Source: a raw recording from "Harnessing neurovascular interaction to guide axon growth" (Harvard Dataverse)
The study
The authors grow human brain endothelial cells (hCMEC/D3, unlabelled) with GFP-labelled human brain pericytes in collagen/hyaluronan gels, where they form microvessels, and test the vessels' barrier. No neurons or axons are described in this assay.

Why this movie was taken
It is one of many fields recorded for the barrier assay, in which 4-kDa FITC-dextran is perfused through the gel, outside the vessels, with or without thrombin. Here the gel is high-hyaluronan, grown under flow to day 5, perfused at 1 µl/min with 10 U/ml thrombin mixed with the dextran (per the paper). Grey is 488 nm fluorescence: GFP pericytes (bright cells) and dextran (diffuse) share this channel; dye-excluding cells or lumens look dark. One confocal plane, 59 frames, 60 s apart, 0 to 58 min; 1.66 µm/pixel as recorded in the caption, image shrunk from 1024 to 768 px. Time 0 is the first frame; perfusion onset is unrecorded. Contrast is fixed, gamma 0.7, and the detector saturates in up to 24% of the field. Not registered, so drift can move cells or take them out of the plane; the view changes abruptly at frame 8 (inferred sample or focus shift). The field may overlap others from the same device and need not contain a lumen.

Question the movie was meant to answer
How does dextran fluorescence change over time in the gel and within any dark, dye-excluding regions when thrombin is present?

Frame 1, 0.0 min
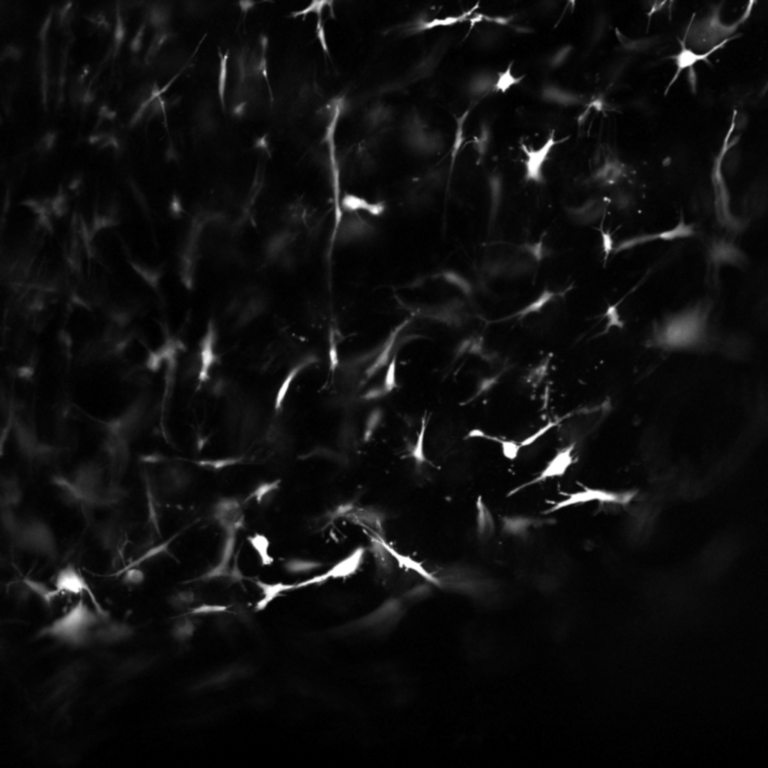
This gel is a simplified brain microvessel bed. Unlabelled hCMEC/D3 endothelial cells are meant to form tubes sealed by junctional proteins, while GFP pericytes extend processes through the collagen/hyaluronan matrix and, where they meet a tube, can support it. The seal may be modest: hCMEC/D3 monolayers make little claudin-5 and are only moderately restrictive [PMC7449095]. Dextran of 4 kDa should diffuse readily through the matrix and cross a closed endothelium more slowly, mainly between cells. In other endothelia, thrombin activates RhoA/ROCK-dependent contraction and lowers barrier resistance within about 3 min [PMC10717653]. Because dye is supplied outside the vessels, a leaky barrier would let it move inward and fill a dark lumen.

At this point little or no dextran has reached the plane: the matrix between cells is nearly black, so almost all the signal is pericyte GFP. The pericytes are well spread, some as long spindles with thin processes, others stellate, which suggests they adhere to and pull on the gel. A few are compact, and small bright puncta near some cells are probably cell fragments or vesicles. Pericytes thin out beyond a curved margin, which may be a gel edge or a cell-free region. Without dye, darkness cannot distinguish a lumen from empty gel, and barrier function is still untested.

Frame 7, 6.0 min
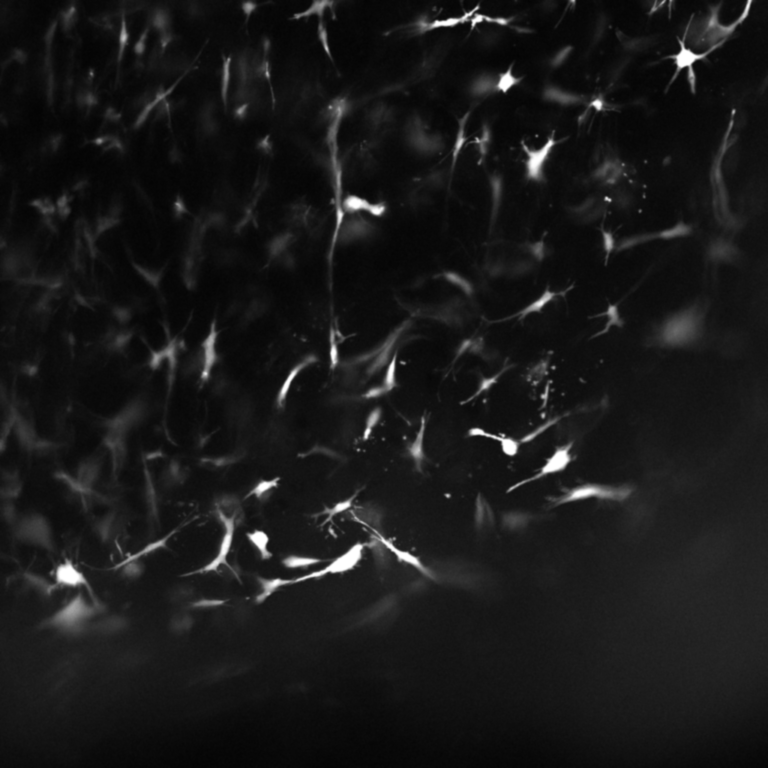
The first dextran has reached the cell-poor region beyond the pericyte margin, probably an open fluid space or sparsely populated gel next to the supply. Fluorescence there steps up between 1 and 2 min, slips back at 3 min, then stays dim and only regains its first level by about 6 min. The abrupt start suggests arrival by flow of a small forerunner, not a steady build-up. The matrix among most pericytes stays nearly black, with a very slight rise near the margin. In water-rich gels, a 4-kDa dextran typically diffuses a few hundred micrometres in five minutes, so a lag across this field more than a millimetre wide needs no endothelial barrier to explain it.

Thrombin, larger at about 37 kDa, should penetrate more slowly, so most cells here have probably met little of it. The pericytes keep their overall shapes, while the bed creeps by several micrometres near its edges. Some processes sharpen while others blur, which fits a small gel or focus drift better than contraction. No dye-excluding lumen can be identified yet, so leakage remains untested.

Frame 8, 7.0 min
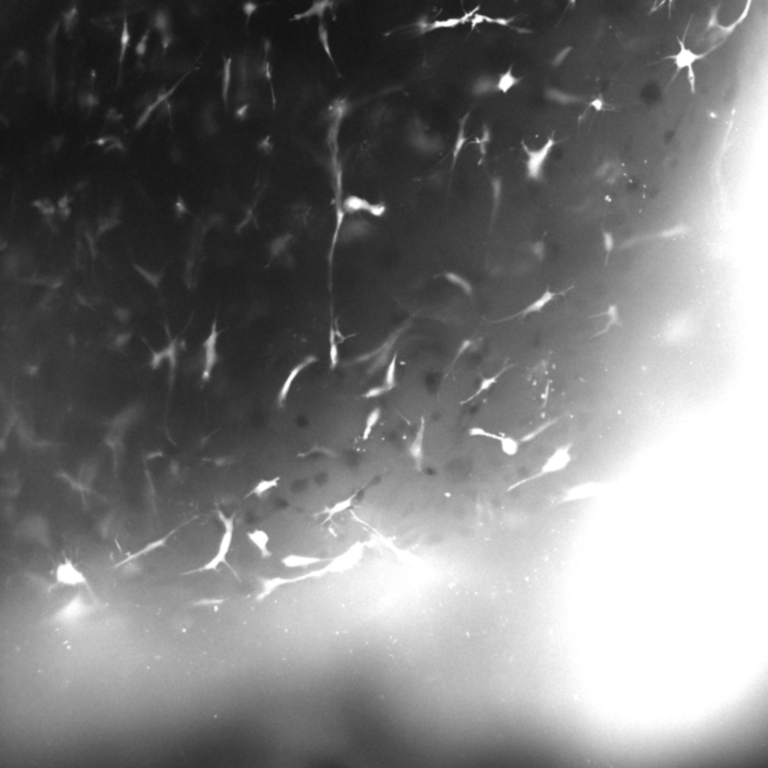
The main dextran supply reaches the gel within this single minute, probably with thrombin, so the faint rise after 1 min was at most a forerunner and exposure is better timed from about now. The cell-poor region goes from dim to saturated, and a graded haze extends several hundred micrometres among the pericytes. Diffusion alone would carry a 4-kDa dextran only 100-200 µm in a minute, so flow through the gel probably helps, though out-of-focus glow may exaggerate the reach. The pericytes hold their positions, so dye arrival, rather than a sample shift, explains the sudden change.

Against the dye, round or oval dark spots a few tens of micrometres wide now appear between the pericytes. These are probably unlabelled endothelial cells or clusters excluding dextran; some could be lumens in cross-section, but no wall is resolved. Pericytes show no clear retraction, and one minute is too short to judge a thrombin response. Leakage can only now begin to be tested, by whether these spots fill.

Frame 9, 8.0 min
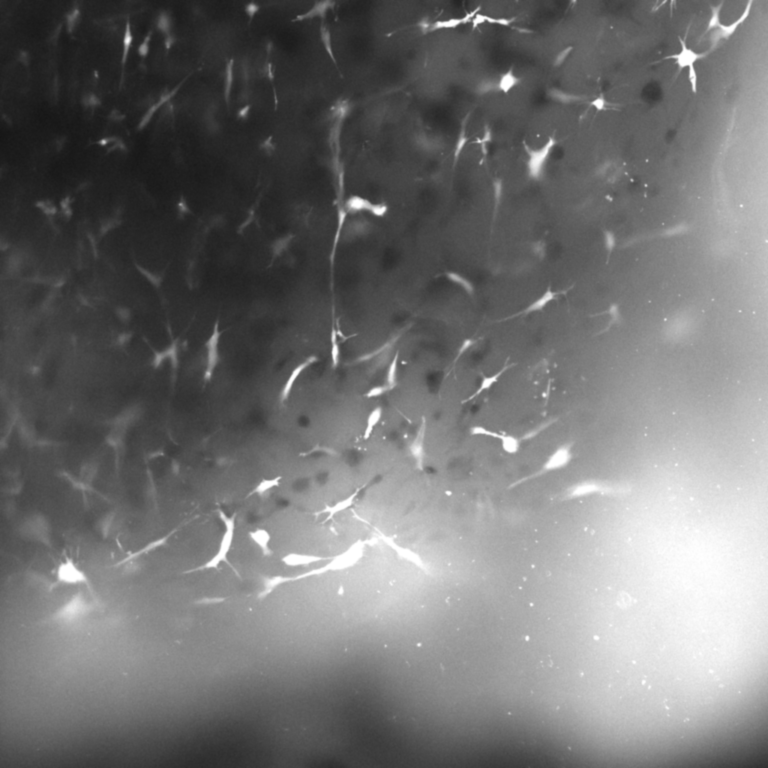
Dextran is now spreading from the open region into the gel. The saturated pool drops to a graded glow within a minute, while the matrix farther in stays lit or brightens slightly, so the surge at 7 min was probably a concentrated pulse that is mixing or being carried away, not a steady supply. Because the haze among the pericytes outlasts that glare, much of it is real dye in the gel; only the part nearest the pool was probably stray light.

Puncta beyond the pericyte margin change position, while those beside pericytes stay put. This supports open fluid there, with particles drifting past cells anchored in gel.

The gel itself is starting to move: the pericyte bed slides as a body by a few micrometres within the minute, more deep in the gel than near the open side, and the pericyte nearest the pool begins to blur. The surge may have pushed or swollen the gel, though stage or focus drift could do the same.

Dye penetration reveals more dark round bodies deeper among the pericytes, and those seen earlier remain dark. They still exclude dextran, as intact cells would, and none shows a resolved lumen wall. Pericyte processes keep their form, so no thrombin-driven contraction is visible yet.

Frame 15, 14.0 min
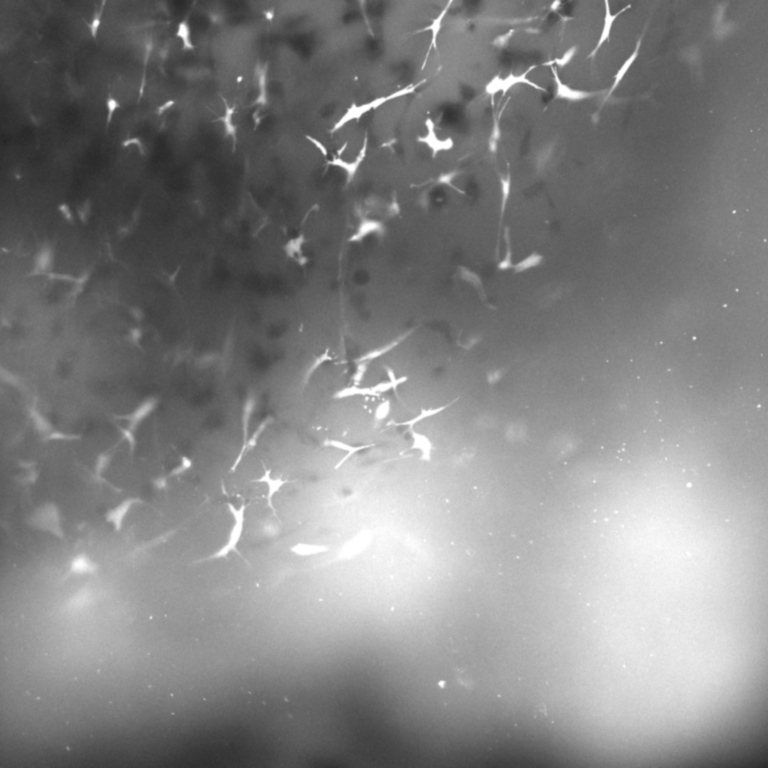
Dextran keeps working its way into the gel: haze in the pericyte-bearing matrix roughly doubles between 8 and 14 min and the farthest, darkest gel rises by a similar factor, though it stays the dimmest. Diffusion from the dye already in place, probably helped by slow interstitial flow, fits this pace. The open pool, no longer saturated, brightens again to near saturation around 11-12 min and then holds, so the supply fluctuates, and my earlier idea of a single pulse washing away looks too simple.

The dye reveals many dark bodies deep among the pericytes, probably unlabelled endothelial cells or clusters. They remain darker than the surrounding gel, so no filling is evident. One, beside a stellate pericyte, already has a lighter centre, but without a resolved wall it cannot be called a leaking lumen.

This is a large movement of the gel. The deepest pericytes slide toward the open side by roughly 35-45 µm and those near it by about half that. Pericytes near the open region fade where they lie while others farther in sharpen, with processes already extended, so a different slice is passing through focus. The gel is perhaps tilting or swelling under perfusion; retraction or new outgrowth would not move neighbours together. A thrombin response therefore remains unproven.

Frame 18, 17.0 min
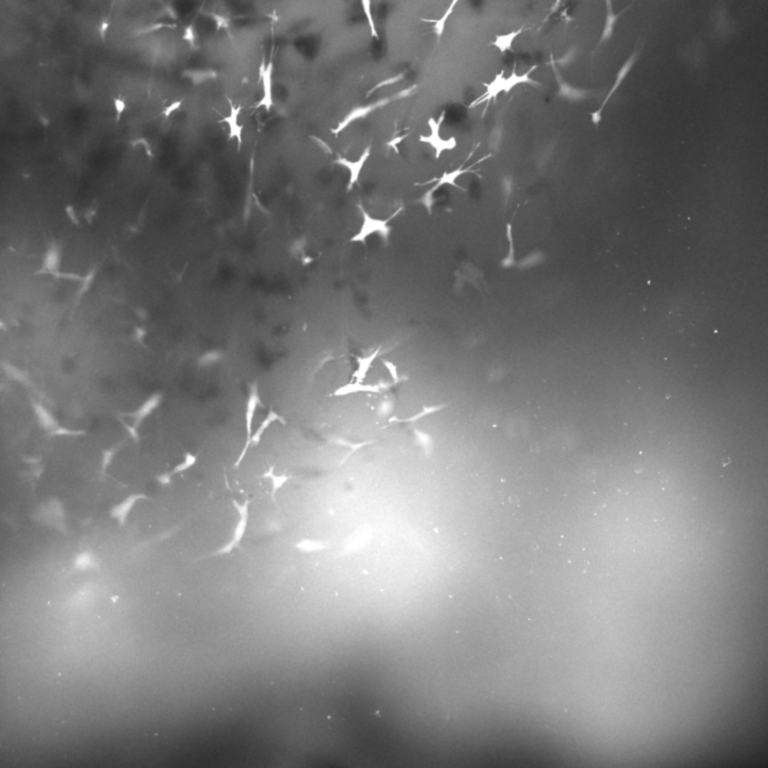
Dextran is leaving the open region while the pericyte-bearing gel still gains a little. The broad pool stays bright through 15 min, then dims sharply by 17 min, while particles keep changing position there, consistent with moving fluid and a renewed dip in supply. Haze along the sparsely populated flank fades too, yet the glow beside the marginal pericytes persists and the deeper matrix continues to brighten. Dye already in the gel is probably still spreading inward, and gel probably gives dye up more slowly than flowing fluid, although a separate fluid pocket could explain the persistent marginal glow.

The gel is still deforming: pericytes farthest from the pool shift sideways by roughly 10-15 µm, more than those near the margin. Several deep stellate pericytes sharpen with their processes already extended as marginal ones blur, supporting movement through focus over retraction or outgrowth.

The dark bodies still exclude dextran, with no clear filling. Because the supply is now falling, their darkness must be judged against adjacent gel, and a thrombin-induced leak remains undemonstrated.

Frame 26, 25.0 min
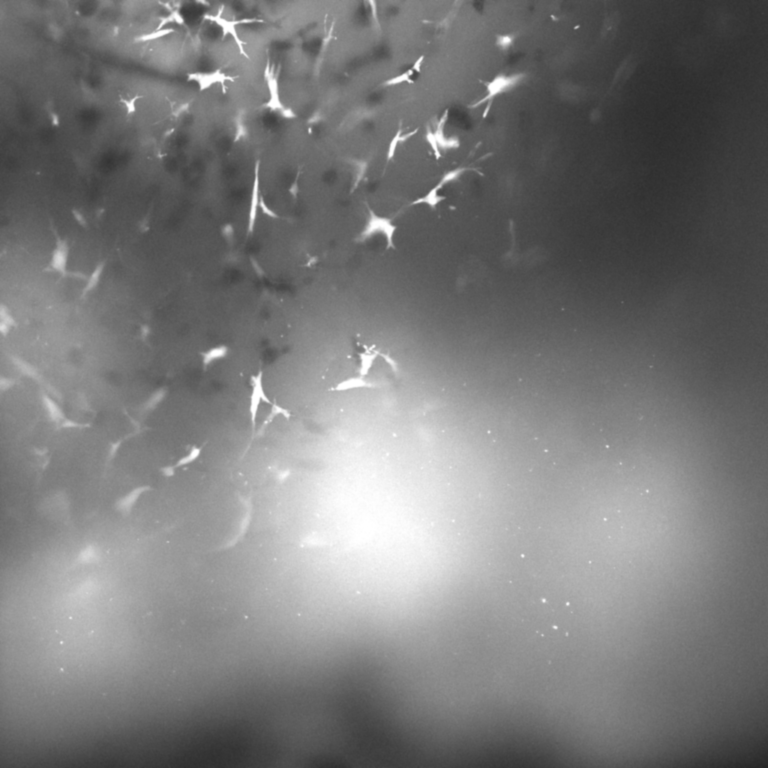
Dextran now builds up both beside the marginal pericytes and in the deep gel. The marginal glow broadens and saturates by about 21-24 min, while the adjacent particle-filled fluid stays at a middling level. The sparse flank dims to its lowest at about 20-22 min and then starts to recover, first at its outer edge. Meanwhile haze among the deep pericytes rises by roughly a third, so dye keeps moving inward or downward from the earlier supply. Slow release alone cannot raise the marginal signal; fresh inflow into a local pocket, or a dye-rich layer moving toward focus, fits better.

The deformation slows and has nearly stopped by the end, leaving a different slice of the culture in view. Marginal pericytes and several deeper ones blur, while others sharpen around dark bodies; one appears draped over a round body. Among the deepest pericytes, a dark band a couple of hundred micrometres long becomes clear and ends near a stellate pericyte. This is the first plausible microvessel segment, though a cord of endothelial cells without a lumen would look the same.

The band and round bodies stay darker than the gel, so no leak is evident. One deep pericyte looks more hunched, but changing focus could explain that as easily as thrombin-driven contraction.

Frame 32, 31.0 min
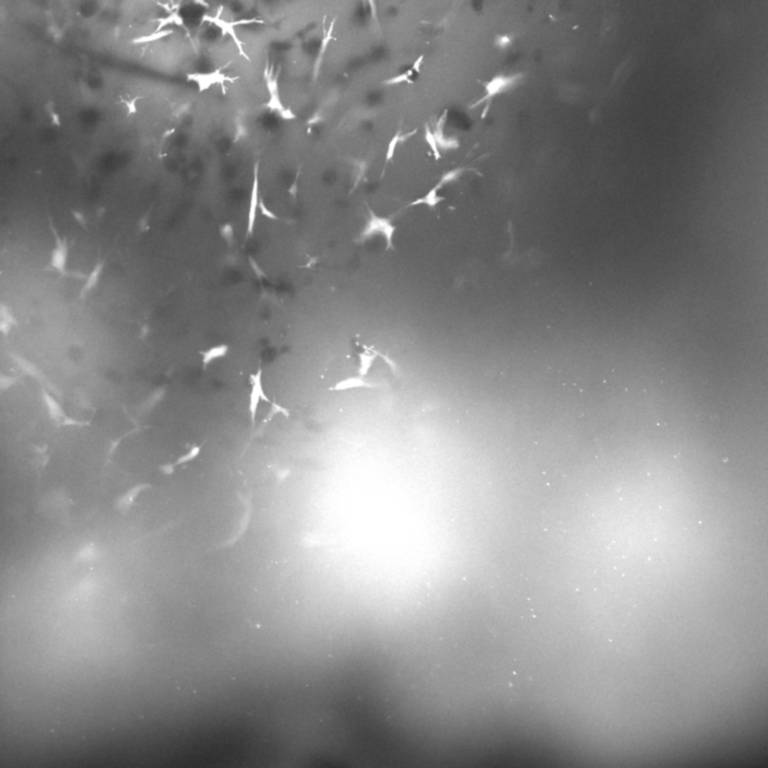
Fresh dextran is being delivered to the open fluid again. The saturated pool beside the marginal pericytes widens, and a second glow farther out in the particle-filled fluid brightens slowly, then steps up between 30 and 31 min. Meanwhile the pericytes barely move and mostly keep their focus, so the gel's deformation has largely settled. Renewed inflow therefore explains the rise better than the dye-rich layer moving into focus that I considered at 25 min. Both glows stay in place while particles reposition every minute, suggesting fixed, deeper fluid pockets that share a supply.

The deep gel changes little, as expected if matrix transport smooths out supply pulses. The dark band and round bodies still exclude dextran about 24 min after the main arrival, with no visible filling. The hunched pericyte holds its shape, giving no support for progressive contraction. This does not prove thrombin resistance: the band lies several hundred micrometres into the gel, so diffusing thrombin may have barely reached it, and a lumen remains unconfirmed.

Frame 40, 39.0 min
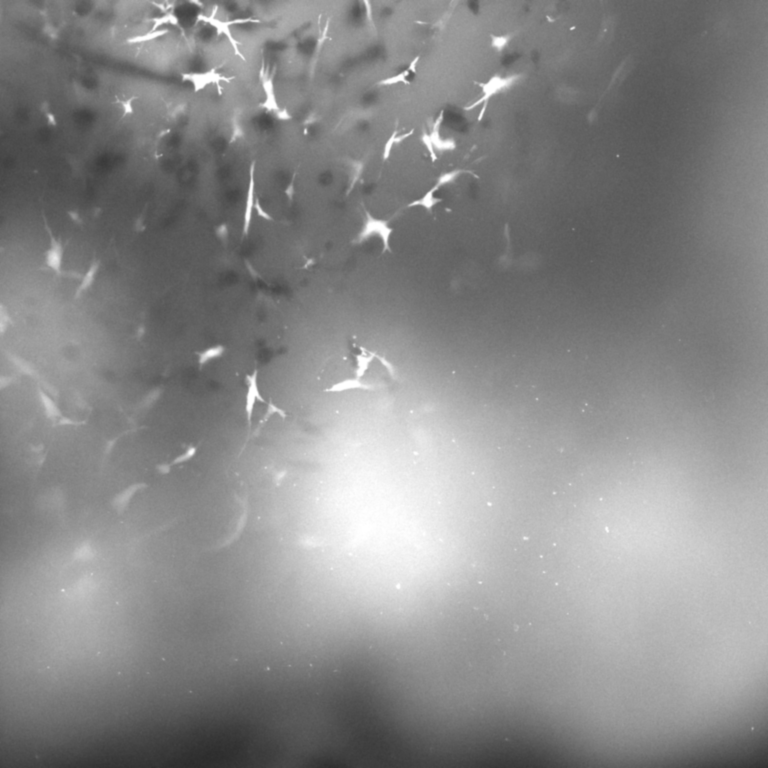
Dextran is evening out across the open side of the culture: the pool beside the marginal pericytes and the second glow ease from their peak at 31 min, while the sparsely populated flank goes on brightening from its outer edge inward, a recovery already under way before this interval, and levels off by about 37 min. Redistribution of dye, or inflow by another path, fits better than a general rise in supply. The deep gel steps up slightly at 32 min and then stops brightening, so its dextran is now near a steady level. Particles appear and reposition within the flank, so at least part of it is probably moving fluid rather than sparse gel. Faint, blurred pericytes hold their places there, perhaps in gel lying above or below that fluid.

The gel has begun to move back: pericytes, dark bodies and band shift together by roughly 5-10 µm, opposite to their earlier slide, with little change in shape or spacing. Relaxation of the gel or a drifting stage would do this; contraction would draw processes in. The band and round bodies, including a sharp-edged one touching a pericyte, still exclude dextran about 32 min after the main arrival. No thrombin-induced leak is visible, but without a confirmed lumen this shows only that the bodies do not visibly fill.

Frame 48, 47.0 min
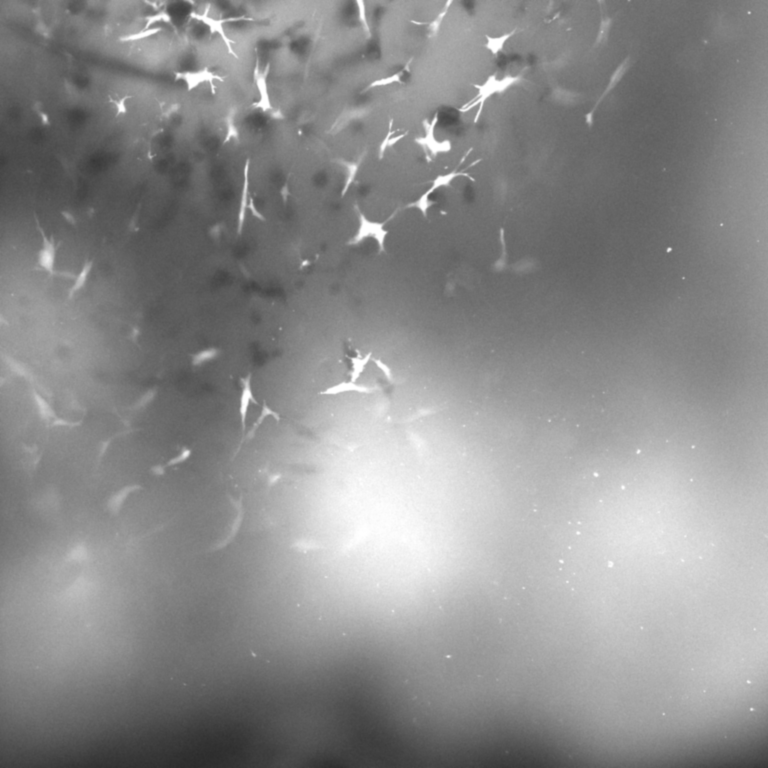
Dextran supply and spread are now close to balance: the pool beside the marginal pericytes and the deep-gel haze hold nearly steady, with only a slight rise in the second glow and the flank.

The gel, however, keeps moving back along the path it took before 25 min, so the stillness at 31 min was the turning point. The pericyte bed shifts unevenly, by roughly 15 µm deep in the gel and 5-10 µm toward the sparse flank. Pericytes along that flank, which had blurred after about 17 min, sharpen again with the same long processes, while a few others blur. This reversal fits a gel relaxing or tilting back through focus, or focus drift, and not retraction or outgrowth; it also supports gel lying just out of plane there.

Short dark streaks stand out beside the marginal pericytes, against the brightest dye. They are probably elongated endothelial cells, and so near the supply they have likely met more thrombin than the deep band. They, the band and the round bodies still exclude dextran about 40 min after the main arrival. That suggests intact cell membranes, but tests junctions only if they enclose lumens, which remain unresolved.

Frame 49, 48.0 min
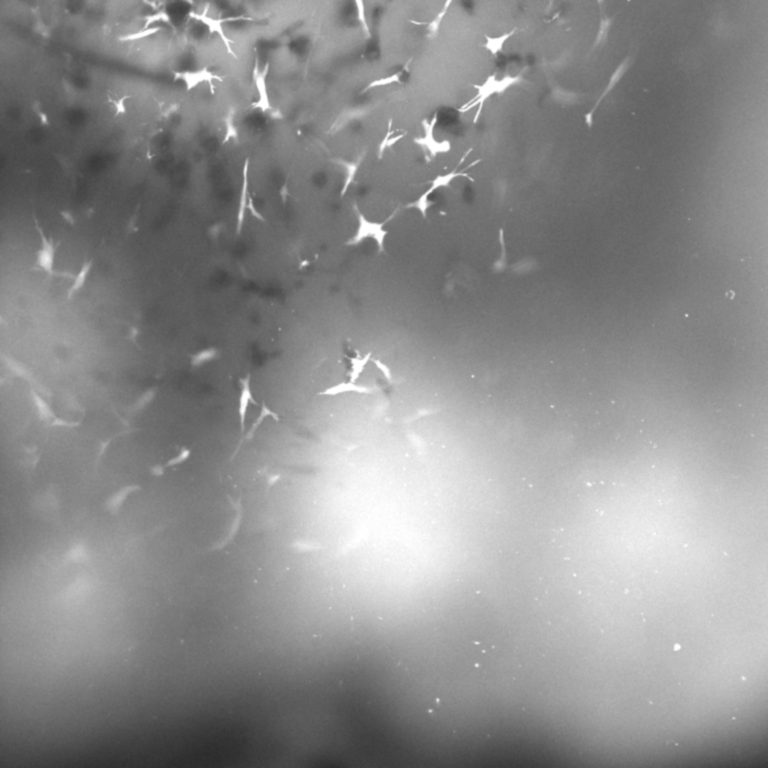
Dextran supply and transport remain close to balance: the pool beside the marginal pericytes and the deep-gel haze hold steady, and the second glow brightens only slightly, too little over one minute to count as a new pulse.

The clearest activity is in the open fluid, where nearly the whole set of particles is replaced or rearranged within the minute, while pericytes shift by no more than a few micrometres. Fluid is therefore still moving past cells held in the gel. Most particles look like small debris, but one newly visible bright body is roughly 15 µm across, large enough to be a rounded, detached pericyte, although a clump of debris or dye is equally possible.

Pericyte processes keep their length and form, giving no sign of contraction. The band, round bodies and marginal streaks still exclude dextran about 41 min after the main arrival, so no leak is visible, but without a resolved lumen the endothelial barrier remains untested.

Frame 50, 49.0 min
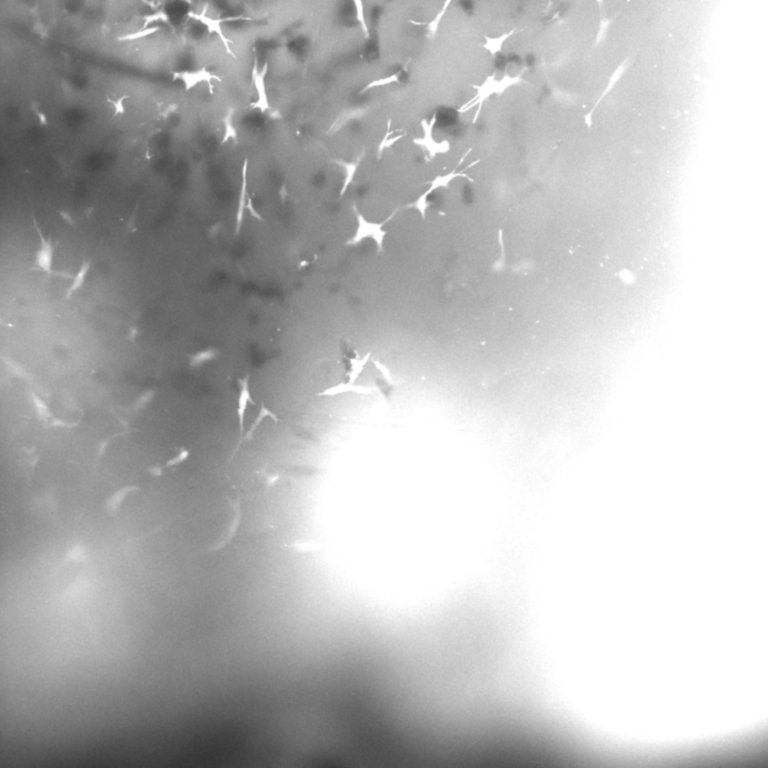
A second large surge of dextran, probably carrying fresh thrombin, reaches the open fluid within this minute, so the balance I described at 47-48 min was only a lull. The outer fluid and the second glow go from middling to saturated, and the pool beside the marginal pericytes saturates too, consistent with a shared supply. Particles are replaced again, and a bright body roughly 35 µm across appears near the sparse flank, perhaps a clump of cells or debris carried by the flow.

Haze also rises several hundred micrometres into the sparse flank, too far for diffusion alone in a minute, so flow or out-of-focus glow must contribute. The deepest gel barely changes.

Pericytes hold position and form. Dark bodies near the flank look lighter but stay darker than their surroundings, and faint new ones emerge there. Light from dye above or below explains this better than filling, so no leak is shown; any response to this new exposure would come later.

